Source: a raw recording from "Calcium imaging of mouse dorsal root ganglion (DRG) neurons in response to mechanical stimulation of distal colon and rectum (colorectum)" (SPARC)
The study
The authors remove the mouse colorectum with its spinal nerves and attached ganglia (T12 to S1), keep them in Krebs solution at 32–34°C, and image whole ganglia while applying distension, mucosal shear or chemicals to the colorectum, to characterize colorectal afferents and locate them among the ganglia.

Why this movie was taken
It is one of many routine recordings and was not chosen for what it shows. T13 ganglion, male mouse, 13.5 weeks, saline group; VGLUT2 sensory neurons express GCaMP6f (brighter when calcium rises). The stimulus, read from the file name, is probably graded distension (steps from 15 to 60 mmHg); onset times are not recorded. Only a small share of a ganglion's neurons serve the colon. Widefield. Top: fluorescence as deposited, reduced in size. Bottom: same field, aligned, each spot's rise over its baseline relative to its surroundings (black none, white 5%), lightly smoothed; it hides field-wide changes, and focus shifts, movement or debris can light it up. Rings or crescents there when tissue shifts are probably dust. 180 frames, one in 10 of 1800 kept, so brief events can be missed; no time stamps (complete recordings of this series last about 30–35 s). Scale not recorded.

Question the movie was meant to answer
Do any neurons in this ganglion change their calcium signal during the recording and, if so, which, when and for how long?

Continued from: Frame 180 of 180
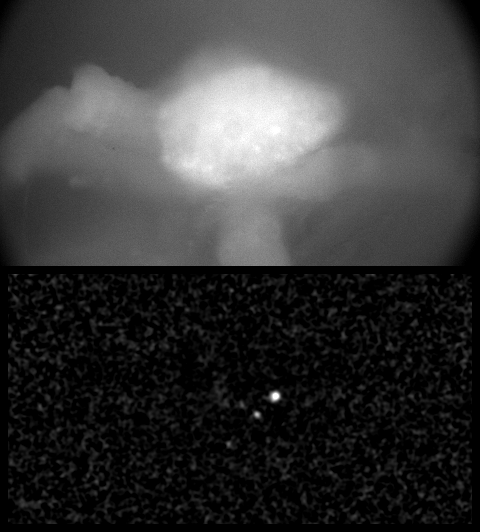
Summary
Sensory neuron somas in this T13 ganglion took up and cleared calcium cell by cell. In sensory neurons generally, spikes from the endings invade the soma, open voltage-gated calcium channels and brighten GCaMP6f, and pumps and buffers then clear the calcium. Times assume a usual 30–35 s recording. A few marginal neurons were already loaded at the start. By about 11 s (frame 62) only two stayed high, probably from repeated spiking. From about 13 to 18 s (frames 69–96) onsets clustered, beginning with a deeper cell and then involving marginal and inner cells, several of them firing again, while others faded. Activity then narrowed to a lower-margin neuron (from about 18 s, frame 99) and two further marginal neurons (about 22 s, frame 120), one of them a member of the early pair. The other dipped and refilled more than once and dominated, with the lower-margin neuron weaker, before fading near 31 s. A deeper neuron began a strong rise in the last second or so, and the recording ended with it still high.

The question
Yes, individual neurons changed their calcium. Which ones is answered partly, and whether distension drove them is not answered. About twelve compact, soma-like spots changed, mostly along or just inside the lower margin. One marginal neuron was bright from frame 1 and declined slowly, reaching its raw floor only near frame 155, although the map loses it by about frame 119. The neuron across the ganglion was high at frame 1, dipped near frame 30, was high again from 33 to about 75, then faded, with a small rebound, by about 105. The mid-movie group rose between frames 69 and 96. The lower-margin neuron was raised from about 99 to the end and the dominant later one from about 116 to 171, both unevenly. The last deep neuron, high from frame 177, has an unknown duration. Other episodes lasted mostly 2 to 5 s. Resting somas kept a steady brightness relative to their surroundings, and neighbours changed in opposite directions, so bleaching or a shared focus shift cannot be the whole cause. Deep blurred patches and the crescents at frame 145 are not secure responses. Missing onset times leave spontaneous bursting possible.

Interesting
1. The same somas fire in repeated episodes. The strong cell at frame 96 is the one above the early pair; both pair members return, at about frames 71 and 108; and the moderate neuron at frame 180 was also active near frames 47 and 90. In the same-layer recording with mucosal shear, the last deep neuron is bright from its first frame, and the dominant late neuron and a pair member fire too. This fits ongoing or intrinsic bursting better than a response confined to distension, though afferents sensitive to both stimuli exist (PMC6513768). Fairly sure of the recurrence, less of its cause. Test: trace registered somas in all 1800 frames with a pressure record, with and without distension.

2. Adjacent neurons often change in opposite directions, which suggests little effective coupling between those somas here. Colonic inflammation is reported to increase gap-junction coupling between satellite glia and make colonic neurons hyperexcitable (PMC4602093). Fairly sure of the divergence, less of its meaning. Test: compare pairwise correlations with and without a gap-junction blocker, and after colitis.

3. Clear responders gather near one margin here, but in the second-layer distension recording of this ganglion several lie well inside it. Which cells are in focus probably explains much of the pattern. Moderate confidence. Test: label colonic neurons retrogradely and image several depths.

